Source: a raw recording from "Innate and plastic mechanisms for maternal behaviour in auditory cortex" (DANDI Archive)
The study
The authors image calcium in excitatory or inhibitory neurons of the auditory cortex of female mice while playing pure tones, recorded pup distress calls, or calls morphed to be faster or slower. Virgin females are compared before and during co-housing with a mother and litter, to ask how much of the cortex's sensitivity to pup calls is innate and how experience and oxytocin shape it.

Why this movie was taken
It is one of many recordings, from the baseline session of a pup-naive virgin female (C57BL/6), before co-housing. Pure tones in half-octave steps were played; sound times are not stored, so no change can be tied to a given tone. Two-photon imaging in vivo of a calcium indicator (which one is not recorded) in excitatory neurons; a cell brightens as calcium rises with firing. One grey panel, 232 frames about 0.26 s apart, 59.14 s in all, cut from raw frames 1114-1347 of 1450. Each frame is a running mean of 3 (0.8 s), lightly smoothed, which blurs fast events; contrast is fixed. Motion and bleaching are not corrected. Scale is not recorded; the picture may be rotated or mirrored. Nobody chose the clip for its content, so it may be uneventful.

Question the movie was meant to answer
Which excitatory neurons, if any, change their calcium signal while pure tones are played to a naive virgin, and when?

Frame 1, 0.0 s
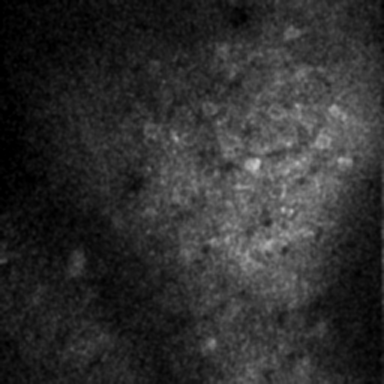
The tissue is auditory cortex in a live, pup-naive virgin mouse, where excitatory neurons carry a calcium indicator. Sound reaches these cells through the thalamus and local cortical circuits; when a neuron spikes, voltage-gated channels admit calcium, the indicator brightens, and the signal then fades as pumps and buffers clear the calcium. How fast depends on the indicator and the burst: in mouse cortex, GCaMP6 signals take from about 0.1 to 2 s to halve (PMC4177405). In mouse auditory cortex generally, each repeat of a tone activates a different sparse set of cells (PMC12685297), and neighbours prefer different frequencies (PMC7331716). The recording asks which cells respond to pure tones before any experience with pups.

At this moment most of the population looks to be near resting calcium. Several somata appear as faint rings around a dim centre, as expected when the indicator stays in the cytoplasm and out of the nucleus. Between them lies a diffuse glow from neuropil, the mesh of dendrites and axons, with short bright segments and paired spots that are probably dendrites or boutons. Dark gaps and one thin dark band are probably blood vessels, which hold no indicator. One compact soma beside that band is brightest and lacks a clear dim nucleus; it may be firing, or simply rich in indicator or unhealthy. Only its change over time can tell.

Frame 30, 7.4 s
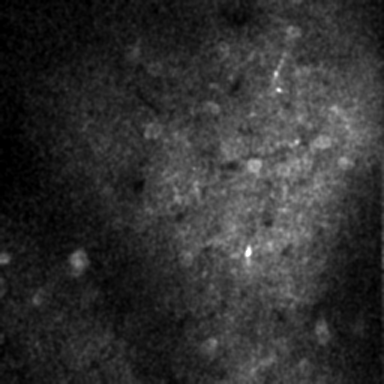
Calcium now rises in a few neurons at separate times, while most of the population stays near rest. An isolated soma at the dim margin brightens by 2.6 s, dims somewhat by 6.1 s and is brighter again at 7.4 s, so it probably fired more than one burst. A second soma, cut by the field edge, peaks near 4.9 s; a third, across the tissue, lights at 6.1 s and is already fading.

Thin processes light up too, most for about a second: a branched set near 2.6–3.6 s, a long fibre at 6.1 s, a beaded one at 7.4 s. A process beside the vessel, running to the compact soma there, flares at 2.6 s with the first of these and with the isolated soma, and its thicker part fades more slowly. These are probably dendrites invaded by back-propagating spikes or local dendritic spikes, or axons with boutons. One compact spot flares near both 2.3 and 7.4 s, suggesting repeated activity in one process, since the tissue hardly shifts sideways.

The compact soma beside the vessel stays steadily bright and now shows a slightly dimmer centre, so high indicator content explains it better than a burst.

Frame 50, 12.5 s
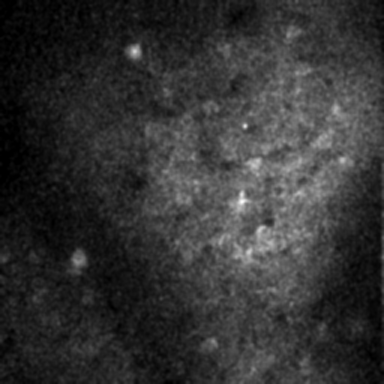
A new neuron becomes strongly active at the end of this interval. A soma at the dim upper margin, which rose only weakly near 8–9 s, is bright by 12.5 s, filling within about half a second as expected when a burst of spikes admits calcium. The isolated soma on the opposite margin reaches its highest signal near 8.2 s, then loses about half of that rise by 10.5 s and levels off well above its surroundings, so it probably clears a burst and keeps firing at a lower rate.

Fine processes again signal briefly and separately. The beaded process and the compact spot stay lit to 8.2 s and have largely faded by 9.2 s, when a curved fibre along the vessel lights for less than two seconds. A small branched process also flares at 9.2 s, fades, and flares again at 12.5 s; this return to the same shape favours repeated dendritic or axonal activity.

The vessel-side soma keeps its brightness through 12.5 s, while a faint soma just below a small dark vessel begins to fill. The upper-margin neuron may therefore be the first of several cells to respond.

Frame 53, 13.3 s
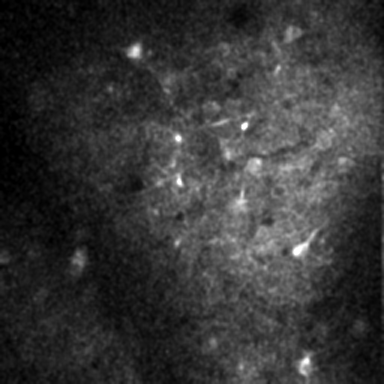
Several neurons and processes light up almost together, the broadest rise so far and probably a real population burst. A soma deep in the field goes from indistinct at 12.5 s to very bright at 13.3 s along with the thick process it sends out, probably its proximal dendrite; calcium filling both suggests a spike burst that propagates back into the dendrite. A second soma near the field edge, compact spots and a thin fibre brighten alongside it, the soma below the small vessel adds a weaker rise, and the neuropil glow climbs by about a tenth. The upper-margin neuron leads by roughly half a second and now shows a process.

These cells may share a drive: a tone, a spontaneous cortical event, or a change in arousal. In other mice, brief whisker and body twitches engage some auditory cortical neurons, and tones can trigger the twitches (PMC13326863). The running mean stretches even a sudden onset, so small lags mean little.

Tissue movement could contribute, because the vessel sharpens briefly, but sideways displacement is only a few percent of a cell's width and the isolated soma dims only a little. Decay in place would confirm firing. The small branched process is already fading.

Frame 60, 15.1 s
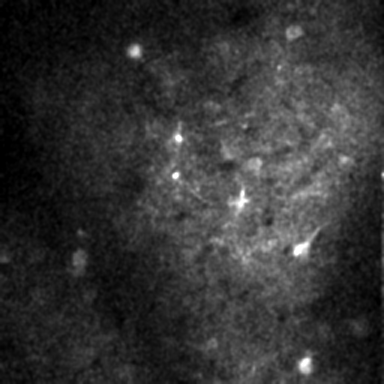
The neurons that fired together still hold their calcium, which supports a shared burst. The deep soma, the field-edge soma and the upper-margin soma reach their highest signal near 14.3–14.8 s and have barely dimmed by 15.1 s, each in its own place. Firing probably continued for a second or more, or clearance is slow. The inactive tissue between them looks much as it did before 12.5 s, so any focus shift near 13.3 s has passed without taking these signals with it. The thick process of the deep soma begins to fade before its soma, as expected of a thinner compartment.

A star-shaped structure changes from a hazy patch with one stalk into a bright core with several short arms, mostly after 14.3 s. It is probably a dendritic branch point or the edge of a neuron. It lies where the small branched process flared at 9.2 and 12.5 s, so a fresh rise in calcium is likely, although slight refocusing could help reveal the arms.

Compact spots behave differently from one another: one near the vessel fades by 14.3 s, one stays bright, and another appears at 14.6–14.8 s with a fine fibre. Such separate timing suits dendrites or axons with their own activity better than one movement of the plane.

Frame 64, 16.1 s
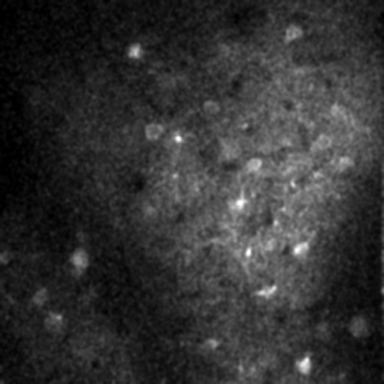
The population burst is now being cleared. The deep soma, the field-edge soma and the upper-margin soma dim together from about 15 s without moving, the neuropil glow is back near its earlier level, and the thick process of the deep soma nearly vanishes ahead of its soma. Calcium pumps and buffers acting after firing slows explain this better than movement, since the inactive tissue keeps its pattern. The star-shaped structure loses its arms but keeps its core, and the lower compact spot fades almost to background within about 0.8 s.

Meanwhile other cells take up calcium. A ring-shaped soma beside the upper compact spot brightens from about 15.4 s, while that spot is dimming, so the two signals are independent and refocusing alone is unlikely. The isolated soma at the dim margin rises again by 15.9 s after several seconds of decline, probably another burst.

A short branched segment deep in the field lights at 15.6 s and a compact spot with a fine fibre by 15.9–16.1 s. These are probably newly active dendrites; a fade while neighbouring somata stay sharp would support that.

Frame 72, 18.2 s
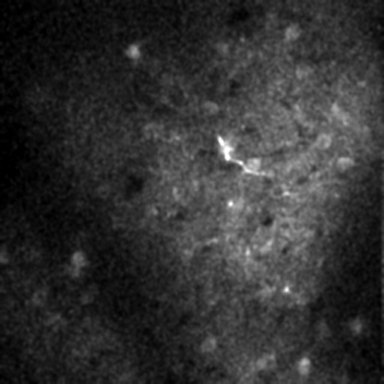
A branched process beside the vessel now shows one of the clearest calcium rises so far. It is indistinct at 17.4 s, lit along its length by 17.9 s and much brighter at 18.2 s, in the same place where it flared more weakly at 2.6 s. The vessel-side soma it passes keeps roughly its shape and brightness, which favours calcium entry over refocusing. Because that soma does not brighten with it, the process probably belongs to another neuron. It may be a dendrite invaded by back-propagating spikes or generating a local dendritic spike. Its length lights too quickly to show a direction of spread.

Before this, at 16.4–16.9 s, scattered processes flare together and fade by about 17.5 s: a compact spot at the rim of the small dark vessel, a spot-bearing fibre near the field edge and the spot that flared near 2.3 and 7.4 s. Somata near them keep their outlines, so these are probably dendrites or axons sharing a brief drive.

The deep soma fades into neuropil by about 18 s, and the field-edge and upper-margin somata dim more slowly, continuing their clearance. The star-shaped structure gives way to a compact spot beside its former core, probably a separate process.

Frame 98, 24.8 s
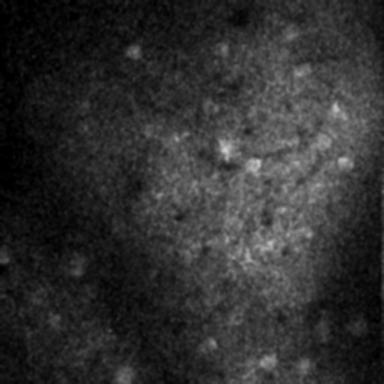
Several cells that fired together at 12.5–13.3 s brighten together again about ten seconds later. Between 22.0 and 23.3 s the deep soma, the upper-margin soma, the field-edge soma, the upper compact spot and the branched process beside the vessel all rise, then fade in place. The somatic rises are about a fifth to a half of the first ones. The rest of the tissue keeps its pattern, so these cells probably share a recurring drive, whether a tone or an internal event.

Earlier, the branched process clears its calcium unevenly: the thin branch loses half its signal in under a second, the thick part in about two. Thin dendrites generally clear faster, having more pump-bearing membrane per volume. The star-shaped structure also flares once more near 19.5 s.

A soma near the lower edge brightens sharply with a short process by 20.5 s, then dims in place over several seconds, while its neighbour does not brighten with it, so it probably fired a burst. A long fibre lights nearby at 20.2–22.0 s and is gone by 22.5 s; it is probably a dendrite or axon, but cannot be traced to that soma. From about 23 s another soma at the lower edge fills and is still bright at 24.8 s.

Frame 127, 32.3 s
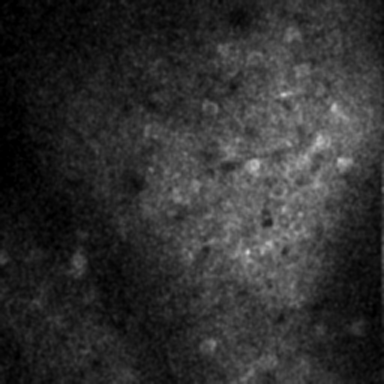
Calcium rises briefly in a few neurons and processes while earlier signals decline. The isolated soma at the dim margin more than doubles its signal by 26.1 s, then dims in place over several seconds, probably after another burst. The vessel-side soma is brighter at 28.2–29.2 s and back near its earlier level by 31.0 s. Because it keeps its position, it probably fired over a high baseline, so the earlier view that indicator content alone explains its brightness needs qualifying.

A branched set of thin processes, the one that lit at 2.6–3.6 s, lights together at 28.2–28.7 s, brightens again near 30.2 s and is largely gone by 31.0 s. Two events in two seconds suggest repeated spikes in one dendritic or axonal tree. A compact spot nearby flares with the second event and is much fainter by 32.3 s, when a short fibre appears elsewhere.

The thick part beside the vessel, the upper-margin soma and both lower-edge somata lose their signals smoothly over several seconds after their separate peaks. Such gradual decline at fixed positions is what calcium clearance predicts, and it needs no change of focal plane.

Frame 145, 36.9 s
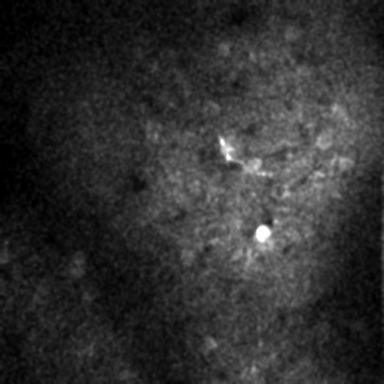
A strong calcium rise ends an otherwise quiet interval. A soma just below a small dark vessel goes from indistinct at 36.1 s to bright at 36.4 s and is the brightest cell in the field by 36.9 s, its usually dim centre masked by the signal, so it probably fired an intense burst, far larger than its weak rise near 13 s. The branched process beside the larger vessel follows within about 0.3 s, with its thick part and the thin branch past the vessel-side soma bright together. This return to much the same shape as at 18.2 and 22.5 s favours repeated dendritic activity, perhaps from back-propagating spikes. No link between process and soma is visible; they may share an input, and the averaging leaves their order uncertain. A slight focus shift could soften some somata, but cannot fill one cell while its vessel stays in place; decay in place would confirm firing.

Earlier, two compact processes flare at 33.0 s and largely fade by 33.8 s. The central ring-shaped soma brightens at 34.6 s and fades by 35.3 s, a small calcium rise or a brief pass through focus.

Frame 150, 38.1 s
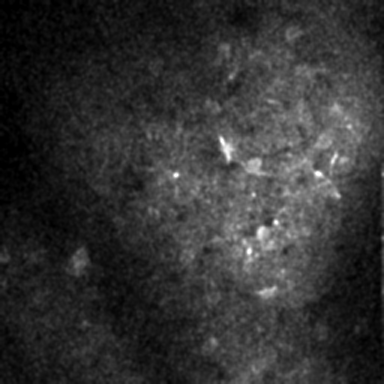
The soma below the small vessel is clearing calcium in place, which meets the test set at 36.9 s and supports a real spike burst. It dims steadily from 36.9 to 38.1 s without moving from the vessel edge, and its interior becomes uneven as the signal drops, though it is still brighter than most neighbours. Pumps and buffers are probably outpacing entry now that firing has slowed.

As it recovers, scattered processes light up together. A compact spot at the vessel's far rim, a short thick process deeper in the field and a spot-bearing fibre near the edge begin by 37.1–37.4 s and strengthen by 37.6 s, when another isolated spot appears. The same structures lit together at about 16 s, when this soma was quiet, so its spikes are not needed to drive them. They are probably dendrites or axons, of one cell or several, that share a drive. Fine fibres near the soma show at 37.6–37.9 s and are nearly gone by 38.1 s.

Beside the larger vessel, the thin branch fades while the thick part stays bright, repeating the earlier uneven clearance.

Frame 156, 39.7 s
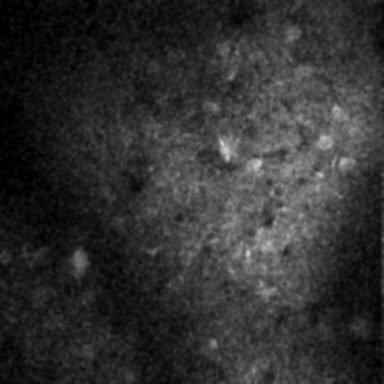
Calcium is falling back across the cells and processes that lit up after 36.9 s, while the isolated soma at the dim margin fires again. Its signal more than doubles by 38.4–38.9 s and then begins to decline in place, its first clear rise since 26 s. The soma below the small vessel keeps fading in place and almost merges into neuropil by about 39.4 s, some 2.5 s after its peak, as expected when pumps and buffers clear calcium after firing slows.

The compact processes go out in turn: the isolated spot is nearly gone by 38.7 s, the one near the field edge dims sharply after that, and the one below the soma, which flared only at about 38 s, holds until 38.9 s, then fades. This staggering suits separate dendrites or axons clearing calcium better than one abrupt focus jump.

The thick part beside the larger vessel changes from a narrow rod into a hazy fan. It did the same after its activity at 18–25 s, so the thinner, in-focus part probably clears first and leaves a glow from out-of-focus dendrite, although a small focus shift could add to it.

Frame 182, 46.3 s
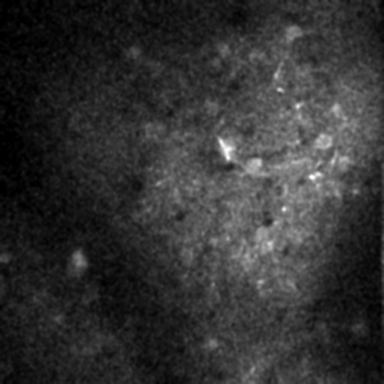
The soma below the small vessel fires again, about five seconds after its first strong burst. It is indistinct at 40.7 s, bright at 42.0 s and brightest at 43.0 s, so calcium probably kept entering through a prolonged or repeated burst. It then clears in place, merging almost into neuropil by 46.3 s. The branched process beside the larger vessel leads this time: it rises at 41.0 s with a curved fibre along the vessel, fades by 45.3 s, then flares at 46.3 s with the soma near rest. Without a fixed order, a direct link between them is unlikely.

Two sets of processes follow. At 43.8–44.0 s a spot beyond the small vessel and a fibre near the edge light as a pair; they are not the ones that lit after 36.9 s. Those earlier ones, at the vessel rim and the spot-bearing fibre, return together at 45.1–45.3 s, as thin branches appear below the soma. Each set probably belongs to one cell or shares one input.

Other somata also fire: the isolated soma at the dim margin rises again from 42.8 s, and a ring-shaped soma toward the upper margin flashes at 44.5–45.6 s.

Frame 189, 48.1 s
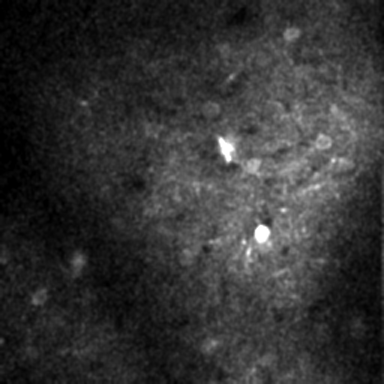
The soma below the small vessel fires again, its third strong calcium rise. It is still a faint ring at 47.6 s, then fills within one sampling step and hides its dim nucleus by 48.1 s, while its surroundings barely change, so a spike burst fits better than refocusing. The onsets fall roughly five to six seconds apart, which could reflect a recurring tone or an intrinsic rhythm; three events cannot decide. A beaded process just below it lights by 48.1 s. The same spot flared near 2.3, 7.4, 16.5 and 30–33 s, when this soma was quiet, so it probably belongs to another cell.

The branched process beside the larger vessel peaked earlier: its thin branch strengthens until about 47.1 s, then fades while the thick part stays very bright, again clearing unevenly. Its lead of about a second further weakens the idea of one shared input. A ring-shaped soma near the field edge rises with it at 46.6–47.1 s and then dims in place, keeping its dark nucleus, probably after a smaller burst. Other rings sharpen by 48.1 s, suggesting a slight focus shift.

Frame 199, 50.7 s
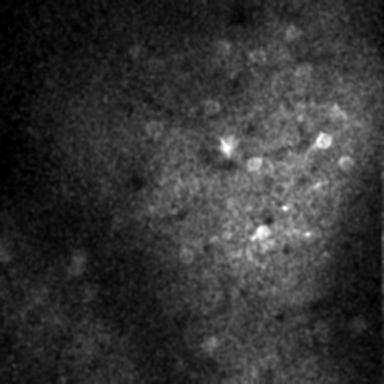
The soma below the small vessel clears its third burst in place: it stays very bright until 48.9 s, then dims steadily, and by 50.7 s its interior is uneven and a bright bump shows at its lower side, either a process or the edge of an adjoining cell. The beaded process beneath it peaks at 48.6 s and is nearly gone by 49.9 s, faster than the soma, as expected of a thin dendrite.

The spot beyond the small vessel and the fibre near the edge that lit as a pair at 43.8 s strengthen together by 48.6–48.9 s. They followed this soma's second and third bursts but not its first, and by very different lags, about two seconds and then half a second. They act as a unit, probably one dendrite or axon or a shared input, but the evidence that this soma drives them is weak.

By 50.7 s a ring-shaped soma near the edge brightens strongly with a faint process, probably after firing. The tissue begins to drift sideways from about 49.5 s, by roughly a tenth of a cell's width, so slight refocusing may contribute where neighbouring rings sharpen and the thick process beside the larger vessel shrinks.

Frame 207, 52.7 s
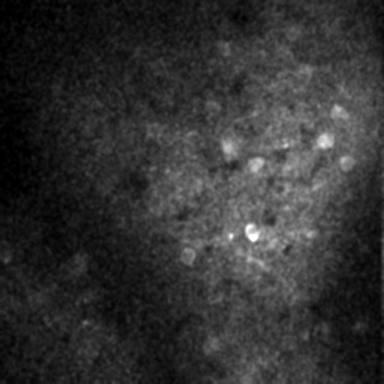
Activity passes to a neuron directly beside the soma below the small vessel. At 50.9 s its outline emerges against the older cell; by 51.5 s it is very bright, and it stays so through 52.7 s, a bright cytoplasmic ring around a dimmer nucleus. The first soma meanwhile keeps clearing calcium and is nearly lost in neuropil by 52.5 s. The bright bump noted at 50.7 s was therefore probably this neighbour's edge. Local excitation or shared input could explain the succession, but so could chance.

The ring-shaped soma near the field edge fills by 51.2 s, its proximal dendrite lit from 50.9 s, and then both dim, the dendrite sooner. This decay in place supports a spike burst. The vessel-side soma brightens at about the same time, 50.9–52.0 s, and then returns to its usual level.

The compact spot beyond the small vessel fades by about 52.5 s, while another flares beyond the newly active neuron from 52.0 s, probably a separate process. The tissue pattern changes near 51.5–52.5 s more than in most of the movie, so a focus shift may exaggerate some changes. It could also help reveal the new neuron, although a filled soma appearing within half a second fits firing better.

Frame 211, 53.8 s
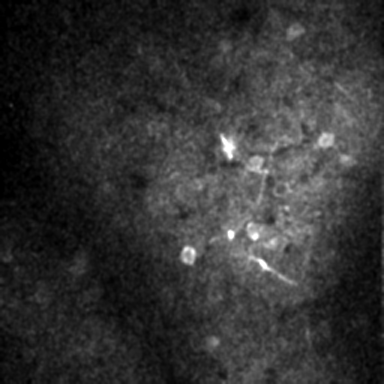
A new group of cells and processes takes up calcium while the neuron below the small vessel clears its own. That neuron dims from 53.0 s, leaving one side of its cytoplasm bright. The older soma next to it shows no clear fourth burst by 53.8 s, although five to six seconds have passed, so its apparent rhythm remains unproven.

A ring-shaped soma beyond the compact spot gives the best evidence of new firing: its outline is already visible at 52.7 s, then its cytoplasm brightens abruptly by 53.8 s, around a nucleus that stays dim. The fibre below the small vessel leads, brightening at 53.0 s and lit much farther along by 53.3 s, as the compact spot strengthens. These are probably dendrites, perhaps sharing a drive with that soma.

The thick process beside the larger vessel brightens again, in the place where it has flared repeatedly, so calcium entry is likely. It also sharpens from haze into arms while a distant edge soma vanishes and small rings emerge, and the tissue now sits slightly displaced from its earlier position. Refocusing therefore probably contributes, including to the thin fibre appearing below the vessel-side soma.

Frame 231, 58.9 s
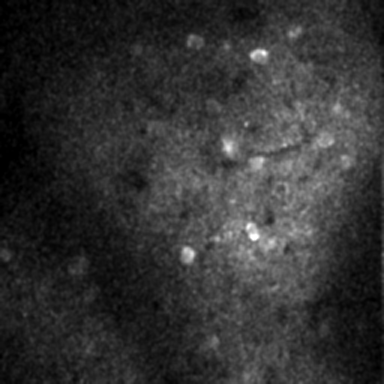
The neuron below the small vessel takes up calcium again: its cytoplasm brightens around the nucleus by 54.5 s and stays bright to about 58.1 s, far longer than one brief burst should last, so firing probably continues or repeats. The older soma beside it shows no strong fourth burst, more than ten seconds after its third onset, so its five-to-six-second rhythm did not persist.

The ring-shaped soma beyond the compact spot peaks near 54.3 s, dips, rises again at about 56.6–57 s and dims in place after 58 s, so it probably fired twice. The fibre below the small vessel clears much sooner, nearly gone by 57.1 s, and the compact spot breaks into faint beads. Another process flares across the small vessel at 55.6–56.3 s, then fades.

A ring-shaped soma toward the upper margin, not the one that fired near 13 s, brightens from 55.6 s and roughly doubles its signal by 58.1 s. It flashed in the same place at 44.5–45.6 s and faintly near 50.7 s, so calcium is the likelier cause. A second ring nearby appears only at about 58 s, as the vessel band sharpens and the thick process softens to haze. It appeared faintly when the vessel sharpened near 13 s too, so refocusing explains it better.

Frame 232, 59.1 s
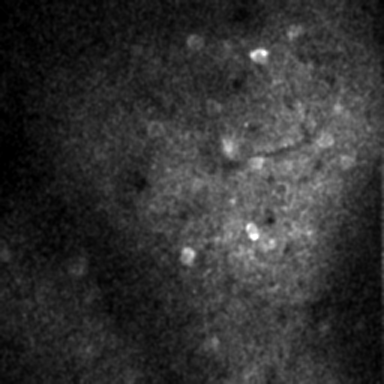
The ring-shaped soma toward the upper margin is still gaining calcium at the end, with its signal strongest along one side of the cytoplasm, while most of the population stays near rest. No other new burst shows in this last sampling step. The neuron below the small vessel stays bright, the ring-shaped soma beyond the compact spot keeps clearing, and the second upper ring is already slightly fainter. The isolated soma at the dim margin, active many times earlier, is now at its dimmest. Adjacent frames share most of their averaging window, so a spike burst starting now would show only in part.

Over the minute, a few excitatory neurons responded, some at different times and some together. The soma below the small vessel (near 36.9, 42–43 and 48.1 s), the group that rose together near 13 s and again near 22.5 s, and the isolated soma with its repeated rises and slow decays give the strongest evidence of firing. Such sparse activity suits naive auditory cortex, but without sound times it could be tone-evoked or spontaneous.

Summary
Excitatory neurons in auditory cortex receive sound through thalamus and local circuits. Spikes admit calcium, the indicator brightens, and pumps and buffers then clear it. Most of the population stayed near rest while a few cells signalled, alone or in small groups. The isolated soma at the dim margin rose repeatedly (2.6, 7.4, 15.9, 26, 38.4 and 43 s). The broadest event came at 12.5–13.3 s, when upper-margin, deep and field-edge somata filled together. They then cleared in place with half-times of about two to four seconds, and rose together again, more weakly, near 22.5 s. A lower-edge soma fired near 20.5 s. The soma below the small vessel filled near 36.9, 42–43 and 48.1 s and cleared in place. A ring-shaped soma near the field edge and the older soma's neighbour followed near 51 s; the neighbour rose again from 54.5 s. Late on, another upper soma brightened. Dendrites or axons flared throughout, usually clearing faster than somata.

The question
The movie answers this partly. It shows which neurons probably changed calcium and when, but not whether tones caused it. The best cases are the soma below the small vessel (three strong bursts), the group at 12.5–13.3 and 22.5 s, the isolated soma, the lower-edge soma (20.5 s) and the field-edge ring (46.6 and 50.7 s). The tissue may have shifted briefly near 13.3 s, but its inactive parts soon looked as before while the somata stayed bright, so firing explains that event better than movement. After about 50 s the tissue drifted by roughly a tenth of a cell's width and its pattern changed slightly. Late newcomers, including the neighbour (from 51.5 s), are therefore less certain, although the late upper soma had also flashed at 45 s. Rises lean toward a spacing near 2.5–2.7 s here and in another baseline session of this mouse, but not clearly beyond chance. Without sound times, all could be tone-evoked, spontaneous or linked to small movements of the animal.

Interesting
1. Small sets of structures act as units. Somata far apart rose together near 13 and 22.5 s. One set of processes lit together near 16.5, 37.5 and 45.5 s, and another pair at 44 and 48.5 s. Neither process set followed the soma below the small vessel consistently, so that cell need not drive them. Each set could be one cell's dendrites or cells sharing an input. Confidence in co-activity is high, in its cause low. Longer recordings aligned to sounds and to the animal's movements, then tracing the processes, would test it.

2. The branched process beside the larger vessel lit repeatedly (2.6, 18.2, 22.5, 36.9, 41 and 46–47 s), and after the strongest rises its thin branch lost half its signal in under a second while the thick part took about two. It may be a dendrite whose branches clear calcium at different rates. I am fairly sure it was repeatedly active, less sure about clearance, because out-of-focus dendrite may add to the thick part. Volumetric imaging with a calcium-independent label would separate these.

3. Activity passed from one soma to its touching neighbour, which then stayed bright for several seconds. Adjacent cells may prefer different sounds, or one may excite the other. Confidence in the succession is moderate, because the tissue was drifting, and in a link low. Tuning curves with silence controls, then paired recordings, would test it.

